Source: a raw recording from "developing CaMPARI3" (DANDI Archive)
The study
CaMPARI is a fluorescent calcium sensor that violet light converts permanently from green to red while calcium is high. It also dims reversibly when it binds calcium, the opposite sign to GCaMP. To develop CaMPARI3, the authors expressed CaMPARI1 and candidate variants in mice with viral vectors and compared them by two-photon imaging of visual cortex.

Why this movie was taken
It is one of many recordings comparing variants, here CaMPARI1 variant 11 delivered by retro-orbital PHP.N-capsid virus. Living mouse phpV11-4 (P60), 140 µm deep by the recording's name, 950 nm, during visual stimulation of unstored type and timing. Left: fluorescence, fixed contrast. Right: same area, each pixel's fall below its 85th percentile in the clip, in noise units (1 black, 17 white), so dimming appears white. The clip is the first 1,800 of 9,640 raw frames, 12 averaged per frame (0.4 s), 0 to 59.6 s. It is a 172x172 px crop of a 512x512 field, enlarged 2-fold and smoothed in time and space; scale unrecorded. Crop and excerpt were chosen using the authors' traces, not at random. Motion and bleaching are uncorrected; these, stray light, vessel shadows and noise mottle can also show on the right. No structures are labelled.

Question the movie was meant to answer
Does this variant's fluorescence change during the recording, and if so where, when and how locally?

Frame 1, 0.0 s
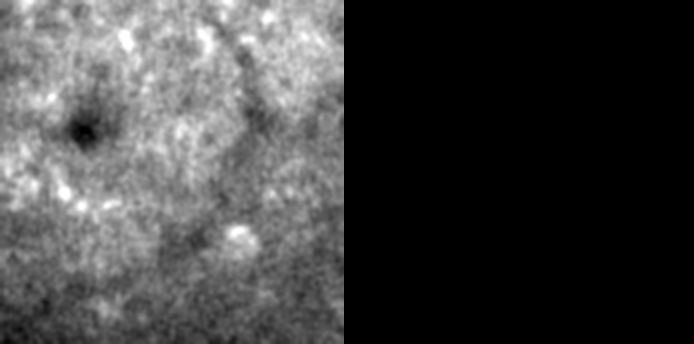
The tissue is living mouse visual cortex, probably upper layer 2/3 at this depth, where neuron cell bodies sit in a mesh of dendrites, axons and glial processes. Virus carried in the blood has delivered the CaMPARI variant widely, so the neuropil fluoresces throughout. One rounded body in the lower part of the field, with a bright cap, is probably a sensor-filled soma, and the small bright spots are probably processes or sensor aggregates. A compact hole in the fluorescence and a narrow curving band probably mark blood vessels, which lack sensor; an unlabelled cell could also make the hole.

When a visual neuron fires, calcium enters through voltage-gated channels, and pumps and exchangers then clear it. This sensor dims while calcium is bound and recovers on release, so activity should appear as a brief, reversible loss of fluorescence. Lasting conversion needs violet light, and none is described here. The recording asks whether single cells, or the neuropil together, dim during visual stimulation.

For now the dimming map is blank: no region lies measurably below its own bright level. That fits low calcium everywhere, but uncorrected bleaching would also make the earliest frames brightest, so a resting state is likely rather than proven.

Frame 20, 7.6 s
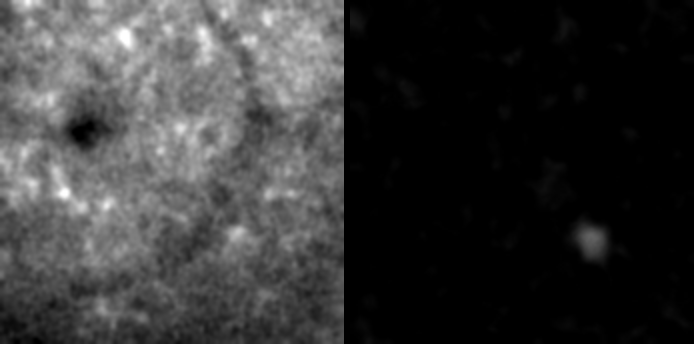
The rounded cell in the lower field has probably begun a calcium response. Its brightness above the surrounding neuropil holds for about 4 s, is down by a fifth at 5.2 s and by nearly half at 7.6 s, when the body is faint and the cap much dimmer. The dimming map shows one compact patch matching the soma, about seven noise units deep. If this is a neuron, repeated firing is probably letting calcium in faster than pumps remove it, so more sensor molecules sit in the dim, bound state; slow sensor binding could also stretch the decline.

The neuropil is meanwhile losing brightness smoothly from the first frame, about 8% by 7.6 s, probably mostly by bleaching. The map barely shows this, because its reference level still lies below these early frames. The soma's loss is later, faster and local, so bleaching does not explain it. Its outline stays in place, making sideways movement unlikely, though a small focus shift remains possible. A bright structure above the probable vessel also fades between about 4 and 6.4 s, less deeply; it could be an active process or a vessel edge. Recovery would be the stronger test, and the link to a stimulus is unknown.

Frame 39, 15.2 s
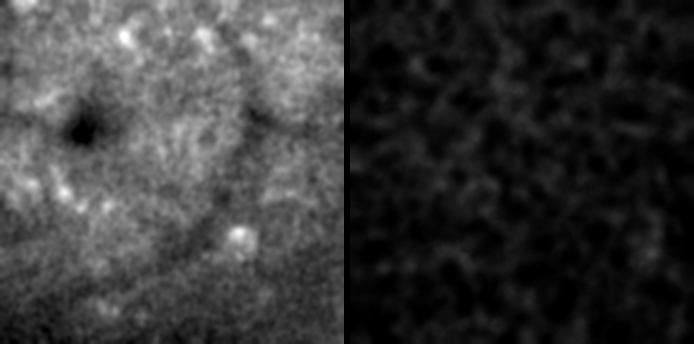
The responding cell has probably cleared its calcium load. Its fluorescence is already returning at 8.4 s, and by 10.4 s it stands as far above the neuropil as before the event. Bleached sensor would not return this way, so reversible calcium binding is now the better reading, though a brief focus shift is not fully excluded. Pumps and exchangers probably lower calcium faster than the sensor reports: purified CaMPARI1 releases calcium at about 0.29 per second, a time constant near 3 s (PMC6202339), so unbinding may set this 2 to 3 s recovery, although this variant's rate is not known here. The bright structure above the vessel also regains much of its brightness by 9.6 s.

The neuropil dimming that spreads over the map from about 12.8 s is not a new event. Neuropil brightness has been falling since the start and slows, if anything, around 15 s; the map lights up only once that decline passes its reference level. Bleaching is the likeliest cause, and no shared calcium entry is needed to explain it. The soma also dims slightly from 13.6 to 14.4 s, no more than some other patches of tissue.

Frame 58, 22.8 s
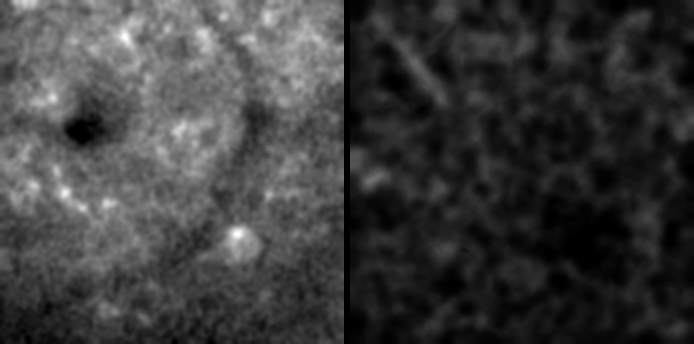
The bright soma shows no second calcium response comparable to the first: it stays well above its surroundings, with only a slight dip near 17.6 s. The dimming map is darkest around it from about 19 s, but this does not show that the cell escapes what dims the tissue. The soma has lost roughly as much brightness since the first seconds as the neuropil has; its early response lowered the level against which the map judges it.

The neuropil keeps fading slowly, by only about 1.5% from 15.2 to 22.8 s, with a pause around 16 to 18 s and no wave or front. This continues the decline present since the first frame, so slow bleaching is the simplest reading, with blood absorption or focus drift possible.

A thin line above the probable vessel appears in the map in pieces at 16.4 and 17.6 s and as a longer line at 22.8 s. That strip was slightly brighter than its flanks for the first 10 s and has since faded to their level; it is not darker than they are at 22.8 s. A lasting change in a vessel edge or process therefore fits better than a new calcium rise.

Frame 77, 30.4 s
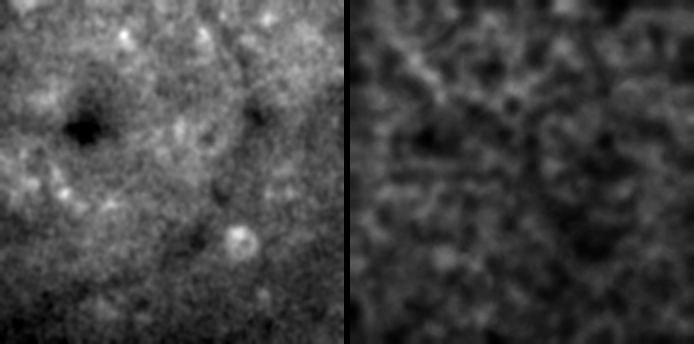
The bright soma still shows no clear second calcium response: its brightness above the neighbouring neuropil stays within about 10% of its level before the first event. At 30.4 s its centre looks darker than its rim, as it would if the nucleus excludes sensor. That contrast is within the soma's ordinary frame-to-frame variation, so it supports the reading as a cell body only weakly and is not evidence that the imaging plane has moved.

The neuropil continues its slow fade, about 3% between 22.8 and 30.4 s, without a wavefront or clear single-cell patch. The fine structure of the tissue keeps its contrast and position, so a focus shift is not needed. Bleaching probably dominates, with blood absorption possible; weak shared calcium entry cannot be excluded.

The thin line above the probable vessel stays one of the strongest features of the map, fading by 26.4 s and strengthening from 28.0 s. Its fluorescence now matches the tissue on either side, so the line mostly records brightness lost after the first 10 s. No distinct process is visible there, so calling it a process was too firm.

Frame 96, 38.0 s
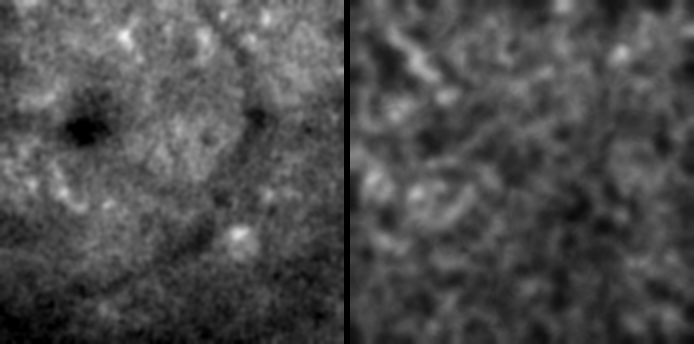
The bright soma loses some of its lead over the surrounding neuropil. That lead is steady to about 34 s, then falls by roughly 15% by 36 s and stays lower to 38.0 s, without a compact dimming patch. A small, sustained calcium rise could do this, but so could bleaching or a slight change in focus, so no second response can be claimed.

The neuropil does not regain its brightness at 31.6 s: it rises by less than 1% and holds level until about 33.6 s. It then steps down by about 2% at 34.4 s, recovers only in part by 35.2 s and is still dim at 38.0 s. The small reversals need something besides bleaching, such as blood absorption, a change in excitation or weak shared calcium entry, laid over the slow fade.

By 38.0 s the map shows patches beside the spots below the vessel hole, about as strong as several others in the field. Those spots have also lost contrast, so they do not establish local calcium entry. The thin line strengthens again from 36.8 s without a clear new process in the fluorescence.

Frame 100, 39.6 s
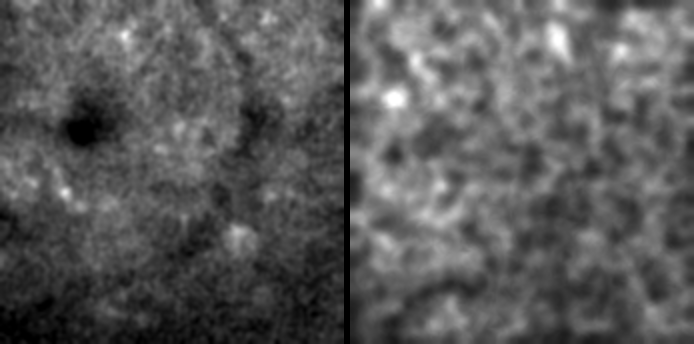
The neuropil dims across the whole field, faster than its slow fade. It loses about 3% of its recorded brightness between 38.0 and 39.6 s, and every part of the field takes part. The tissue stays in register and its fine structure weakens only about as much as the mean, so sideways movement or blurring is not a good general explanation. A shared loss fits better: more blood absorbing light, lower excitation, or dendrites and axons taking up calcium together. In mouse visual cortex, gratings dim even calcium-insensitive GFP through blood vessel changes (PMC12119086), so this need not be calcium.

Two bright structures lose more than the tissue around them, one just above the vessel hole and one near the top of the vessel-like band. These could be locally displaced vessel edges or active processes.

The bright soma loses more too, about 7% of its recorded brightness, and its lead over the adjacent neuropil shrinks by a fifth and is still shrinking. A weaker second calcium rise is therefore possible, on top of the shared change; a small focus shift could also take more from a compact bright body.

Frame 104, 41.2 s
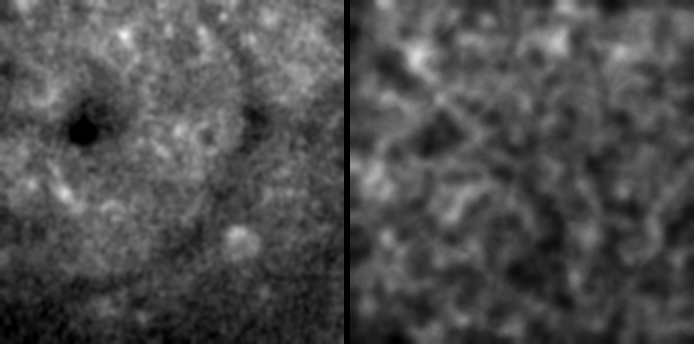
The tissue is recovering from the field-wide dimming, and the soma follows a little behind it. The neuropil is dimmest at 39.6 to 40.0 s and is back at its 38 s level by 41.2 s. The soma reaches its minimum at 40.0 s, with its lead over adjacent neuropil down by more than a quarter, and has recovered only about half of that by 41.2 s. Its loss at 40.0 s is larger than in any comparable patch of tissue away from it. This is about half the size of its first event, so a weaker, briefer calcium rise is a real possibility, and the earlier statement that no patch formed needs softening. The coincidence with the neuropil's loss keeps shared absorption or a small focus shift open.

The vessel hole becomes more compact and the bright structure above it reappears with the recovery, so some local displacement may contribute. The rest of the tissue held its position and most of its contrast throughout, so displacement is not established as the main cause. The structure at the top of the band returns more slowly.

Thin dim lines remain beside the vessel hole; edges or fine processes could produce them.

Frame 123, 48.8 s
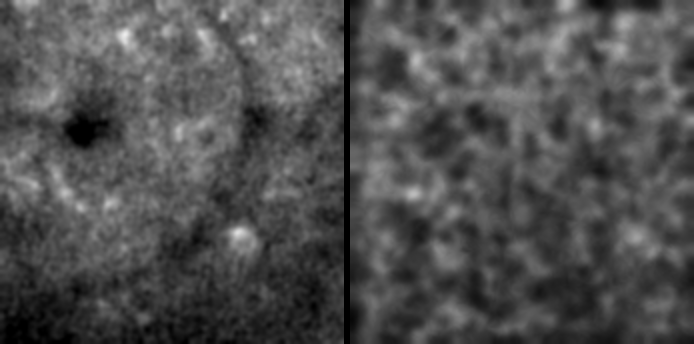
The soma and the neuropil dim and recover together in small, repeated dips. The soma's lead over adjacent neuropil is nearly restored by 42.4 s, shrinks by about 15% at 43.2 s and again near 47 s, and is back by 48.8 s, when cap and rim are clear. Each dip matches a 1 to 2% loss in the neuropil. These dips are smaller than the one at 40 s and do not stand out from other patches of tissue, so they are not evidence for separate calcium responses. A small dimming spot on the cap at 46.4 s, nearly gone by 47.6 s, belongs to the second of them.

The clearest local change is in the bright structure just above and beside the vessel hole. It fades at 46.4 to 46.8 s and returns by about 48 s, as it did near 40 s. A repeatedly active process could do this, but so could a vessel edge moving as the vessel changes calibre; the hole's changing outline favours the latter without proving it.

Between dips the neuropil holds nearly steady at its reduced level, without a front or stable patch. Earlier bleaching probably accounts for most of that lost brightness.

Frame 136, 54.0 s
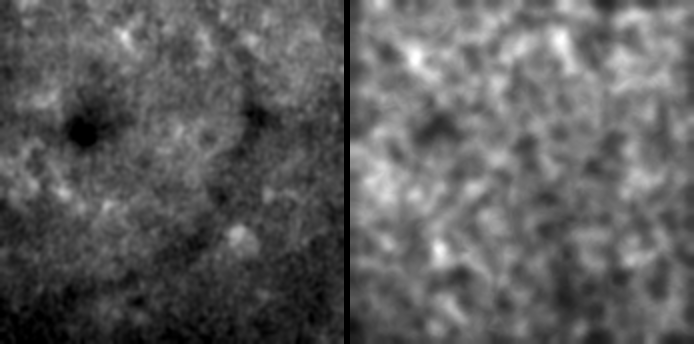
The neuropil dims again across the field. It dips at 49.6 s, eases around 50 to 51 s, and falls by about 3% to 54.0 s. The loss is broad, and the fine structure of the tissue fades less than the mean brightness, so drift through the imaging plane is not needed as the main explanation. Blood absorption, a change in excitation or shared calcium entry could all do this; steady bleaching alone would not produce the easing. Two of the strongest patches again lie above the vessel hole and near the top of the vessel-like band. The dark-centred cell sharpens around 51.2 s and softens again, so a little local movement or noise may contribute.

The soma's lead over adjacent neuropil is largest at 51.2 s and then shrinks by about a fifth by 54.0 s, with its cap softening. It sinks with the neuropil but by more, as it did near 40 s, so a small calcium rise is possible and cannot be told from the shared change here. A weak patch in the neuropil just beside it persists from 48.8 to 51.2 s and is gone by 52.4 s. A small process taking up calcium is possible, but the patch barely exceeds the surrounding mottle.

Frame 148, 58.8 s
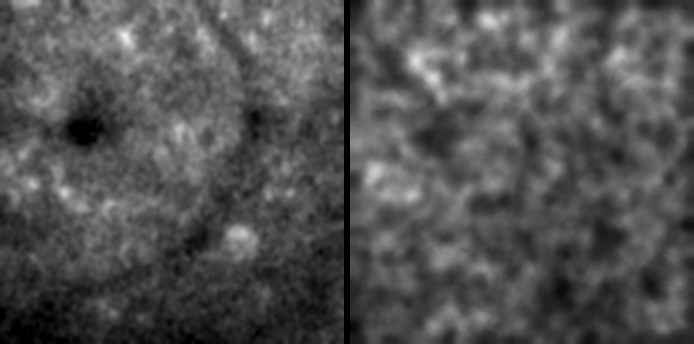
The neuropil recovers from its latest dimming, which is deepest at about 54.4 s, eases by 55.6 s and is over by 56 to 57 s, leaving the tissue at its lowered level. Bleaching cannot reverse. The loss was spread over the whole field, and the tissue's structure kept most of its contrast, so blood absorption, excitation change or shared calcium entry explain it better than tissue leaving the imaging plane. A small movement may still accompany it, since the spots below the vessel hole look sharper by 58.8 s.

The bright soma is dimmest at 54.4 to 54.8 s, with its lead over adjacent neuropil down by about a quarter, and regains most of that by 56.8 s. As at 40 s, it loses more than the neuropil. A weaker calcium rise is possible, but the shared timing means it cannot be separated from the field-wide change.

The short streak above the vessel hole remains among the strongest features of the map. It marks tissue that was brighter in the first 10 s, so it records a lasting loss better than an active dendrite.

So far, the soma's 5 to 10 s loss and recovery is by far the clearest probable local calcium response; its stimulus link remains unknown.

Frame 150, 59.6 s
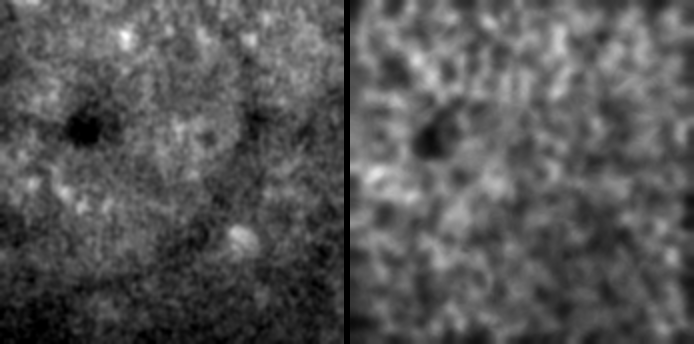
The tissue shows no new calcium response in the last 0.8 s. The bright soma keeps its cap and forms no dimming patch, so its calcium has probably stayed low. The neuropil changes by only about 1%, as fine mottle without a front or a new compact patch; the image is grainier here too, so noise probably accounts for much of that. The map is broadly bright because the tissue is now well below its early level. The streak above the vessel hole looks more broken but remains among the map's strongest features. A patch beside the spots below the hole also persists, without evidence that it is local calcium entry.

Over the minute, this variant's clearest change is one reversible dimming confined to the soma, probably a calcium rise and clearance. The soma and neuropil also faded slowly from the start, probably by bleaching. Brief field-wide dips near 40 and 54 s took extra brightness from the soma, so weaker responses there are possible. Those dips have no settled cause: blood absorption, excitation, shared calcium entry and slight movement all remain. Stimulus timing and bleach- and motion-corrected traces would be needed to call any of them a visual response.

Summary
In this visual cortex, the virally delivered CaMPARI variant fills neuropil and at least one bright soma, probably a neuron. The sensor dims while calcium is bound and brightens on release, so a calcium rise should appear as a reversible loss of fluorescence.

The soma probably had one clear calcium response. Its brightness above the adjacent neuropil began to fall after 4 s, was down by nearly half at 7.6 s and was restored by 10.4 s, as expected if calcium entered and was then cleared.

The neuropil faded smoothly from the first frame, losing about a fifth of its recorded brightness by the end, more than half of that in the first 15 s. The dimming map shows this only from about 12.8 s because of its reference level. Bleaching is the likeliest cause. The soma faded by a similar absolute amount. Brief field-wide dips of about 3%, near 39.6 and 54.4 s, then reversed. The tissue kept its position and most of its structural contrast during them, so movement is not established as their main cause; blood absorption, excitation changes or shared calcium entry could contribute. The soma lost more than the neuropil in both.

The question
The movie answers this partly. Fluorescence does change. The most convincing local change is confined to the soma in the lower field, from about 4 to 10 s, deepest near 7.6 s. A calcium response is the likeliest reading, but a brief focus shift is not fully excluded.

Smaller soma dips at 40.0 and 54.4 to 54.8 s, about half the size of the first or less, may be weaker responses, but they coincide with field-wide loss. A bright structure above the vessel hole also faded and returned near 6, 40 and 46.5 s; it could be a process or a moving vessel edge. The neuropil changes are slow fading plus brief, broad dips of unresolved cause. Stimulus timing is missing, so no change can be called a visual response.

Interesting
1. The soma took about 3 to 4 s to dim and 2 to 3 s to recover. Purified CaMPARI1 releases calcium with a time constant near 3 s (PMC6202339), so slow sensor kinetics could set the recovery; a burst of spikes or slow clearance could also shape it. Confidence is moderate that the event is real and low on its cause. Simultaneous cell-attached recording would separate firing from sensor kinetics.

2. The soma lost about a quarter to more than a quarter of its lead over the adjacent neuropil during the two strongest field-wide dips, and at 40 s it lagged the neuropil slightly. The cell may have fired with a shared network event, or a focus or absorption change may have affected it more. Confidence is low. A calcium-insensitive fluorophore in the same cell, with repeated stimuli, would test this.

3. The field-wide dips, about 15 s apart, spared most structural contrast. In mouse visual cortex, gratings dim even GFP through blood vessel changes (PMC12119086), so haemodynamics are a candidate beside shared calcium. Confidence is moderate that the dips are real and low on cause. A vessel dye, running and stimulus records, and fast volumetric imaging would separate blood, movement and activity.

